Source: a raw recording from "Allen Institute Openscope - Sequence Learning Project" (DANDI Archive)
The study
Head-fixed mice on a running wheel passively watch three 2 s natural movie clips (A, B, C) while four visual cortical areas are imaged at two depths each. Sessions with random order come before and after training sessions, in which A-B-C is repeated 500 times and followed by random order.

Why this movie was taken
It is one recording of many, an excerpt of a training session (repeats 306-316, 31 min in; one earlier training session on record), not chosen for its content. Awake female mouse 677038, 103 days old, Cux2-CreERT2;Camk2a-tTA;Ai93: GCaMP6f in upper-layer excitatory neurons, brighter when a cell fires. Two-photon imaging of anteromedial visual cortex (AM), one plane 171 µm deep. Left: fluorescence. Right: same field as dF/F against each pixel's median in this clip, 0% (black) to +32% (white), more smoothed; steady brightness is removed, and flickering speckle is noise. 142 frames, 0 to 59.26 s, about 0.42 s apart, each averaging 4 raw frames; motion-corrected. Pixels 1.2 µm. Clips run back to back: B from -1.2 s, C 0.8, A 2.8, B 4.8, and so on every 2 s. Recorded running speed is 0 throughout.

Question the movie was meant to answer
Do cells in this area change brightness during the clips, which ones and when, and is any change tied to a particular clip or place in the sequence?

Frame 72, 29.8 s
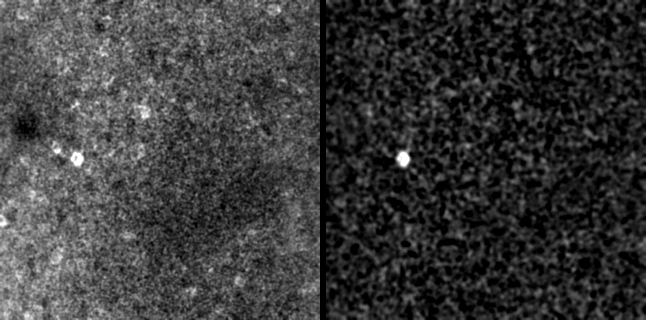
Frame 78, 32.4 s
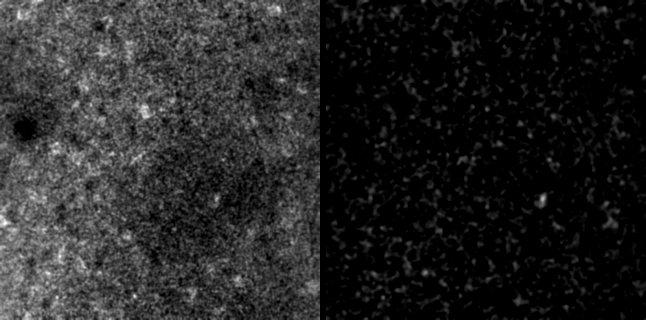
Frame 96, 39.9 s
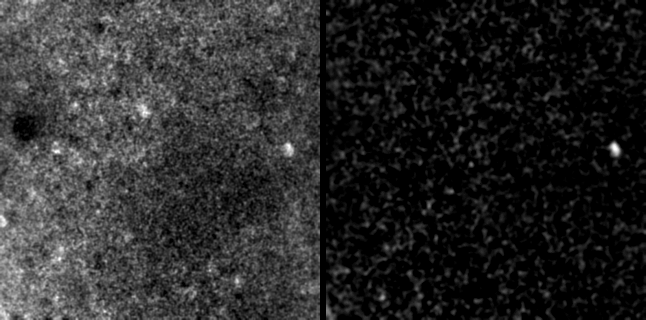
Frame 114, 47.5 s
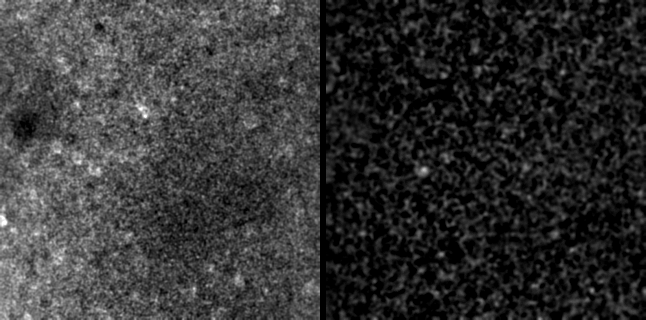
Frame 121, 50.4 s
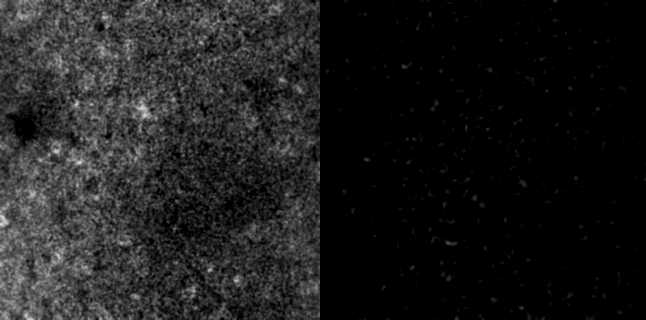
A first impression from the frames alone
One neuron keeps an elevated calcium signal for about 7 s, across a full A-B-C cycle. Seen: the soma appears at 34.9 s, swells to about 46% by 36.6 s, is still 26% at 39.9 s and is a faint residue by 43.7 s. Notes put the fade constant near 2.7 s, while most cells here lose about two thirds of their signal in one 0.42 s frame. Known: GCaMP6f clears within several hundred milliseconds after brief firing, so indicator kinetics alone do not explain the fade. Inference: spiking that tapers over seconds (persistent or state-driven), or a cell with abnormal calcium buffering or clearance. It began near B's onset but declined through the next B, so B is unlikely to drive it.

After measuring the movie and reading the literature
One cortical neuron's calcium signal lasted seven seconds
In an awake, still mouse watching movie clips, one visual-cortex neuron brightened once for about seven seconds and faded more slowly than any other event measured in that one-minute clip; whether it kept firing, or fired for about two seconds and cleared its calcium slowly, could not be tested.

The test that would settle the cause could not be run: this cell has one event, no spikes were recorded, and its matched site was silent in both other sessions of the same mouse. What follows separates what is seen from what is inferred.

Seen. A neuron near the right edge, quiet for 34.5 s, brightens in one 0.42 s frame, rises until 36.6 s and fades to baseline at about 44.6 s. It is the longest of 25 detected events in this movie, 7.1 s above 10% against 2.5 s for the next, and the slowest to fade, 1.9 s by threshold crossing against a median of 0.35 s; an exponential fit gives 2.7 s. The same fit returns 0.3-1.0 s for three fast events. Across six movies 3 of 269 events reach 7 s, and one weak, bumpy event fades more slowly by the crossing method, so it is rare but not unique.

Could processing have made it? Clipping did make the apparent 46% plateau: up to 82% of the cell's pixels sit at the display ceiling. Leaving them out, the signal rises for 1.7 s and then declines. The tail is mostly unclipped. Averaging four raw frames cannot stretch an event to 7 s, but can hide fast fluctuations and so make intermittent firing look smooth. The field did not move by more than 0.1 pixel. A one-minute excerpt cannot show how often the cell does this.

Inferred. I lean (0.45) to about two seconds of strong firing followed by slow clearance, because a nearby process dims by 37.8 s while the soma stays bright. Several results weaken this: the process was slightly bright before the soma, so it may belong to another cell; fit residuals exceed baseline noise; and with ordinary indicator kinetics the same data read as firing that tapers to 41.6 s, which I put at 0.35. A cell with unusual clearance or nuclear indicator (0.15) is untested; a central concentration at frames 97-99 does not persist.

Clip B had 10 presentations and one event, so it does not drive this cell reliably. Nothing is claimed about AM neurons in general.

The nearest opened paper, PMC8285106, mentions prolonged depolarization events with very large calcium signals in some neurons, from cell-attached work in related mice, without duration in the passages read. In the same line, published decay fits stop at five spikes, so the expected decay after a heavy load is unknown to me. What is left as new is one described event, probably of a known kind; interest is low.

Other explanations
1. Firing tapering over 5-6 s (persistent or state-driven), about 0.35. With an ordinary 0.45 s kernel the input stays positive to about 41.6 s, 53% of it before 37.1 s. For: multi-second activity occurs in other cells. Against: those fluctuate more; but averaging four frames could hide fluctuation. Not excluded.
2. Unusual buffering/clearance, or indicator in the nucleus, about 0.15. For: at frames 97-99 the 3-4.5 px ring is 54% of the centre against 84% at onset; the matched site in rec_16014633 looks bright and largely filled. Against: the ratio returns to 66% (frames 100-102) and 79% (103-105), so there is no steady concentration; the baseline here is not a bright filled body. Needs a second event; none.
3. Reliable drive by clip B or by sequence place, below 0.03: 1 of 10 B presentations. Onset coincides with B onset to within one 0.42 s frame, which one event cannot interpret.
4. Motion, focus or display artefact, below 0.02. No reference channel, so a purely local axial shift was not directly tested; a flat surround and a fast neighbour argue against it.
5. Epileptiform event, below 0.02: those are brief and widespread.

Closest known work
Nearest opened: PMC8285106, Allen two-photon GCaMP6f in awake mouse visual cortex. Says cell-attached plus two-photon recordings showed 'prolonged depolarization events' in some neurons with very large calcium increases (citing Ledochowitsch et al. 2019, not opened); ground truth included 17 Cux2-Ai93 recordings; modal decay tau 0.359, close to the 0.35 s median here. Same: line family, indicator, large events. Differs: passages read give no duration or decay for such events; no spikes here. What is left as new: only the description of this one slow event in AM; the match of kind is likely but unproven.
PMC8060029 (opened): Cux2-f cell-attached plus imaging; decay fitted for 1-5 AP events, bursts over 5 APs excluded, so heavy-load decay is not given.
PMC11630621 (opened): seconds-long firing in rat prefrontal layer 2/3 cells after a spike train under muscarine; slice, drug, voltage.
PMC7459331 (opened): prolonged bursts in sparse layer 2/3 auditory cells, reliable and stimulus-bound, unlike this.
PMC9699699 (opened): nuclear GCaMP accumulation; wider calcium oscillations in culture.
PMC5604087 (opened): epileptiform events, 1 of 7 Cux2;Camk2a;Ai93 mice; brief, widespread.
PMC12483510 (opened): CA1; nothing found on decay. PMC3777791 not available.

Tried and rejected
Motion or field drift; whole-field flicker; slow fit by construction (control cells fit fast); reliable clip B drive. Radial profile as a nuclear test: not decisive, and the ratio recovers late. Same-cell comparison across days: silent. I first took a bursting cell in rec_16014633 (y118 x242) for the target's neighbour; the registration offset does not support that, so it is not used. Deconvolution cannot choose between clearance and firing because the answer follows the assumed kernel. No search left to look for papers on prolonged depolarization events.

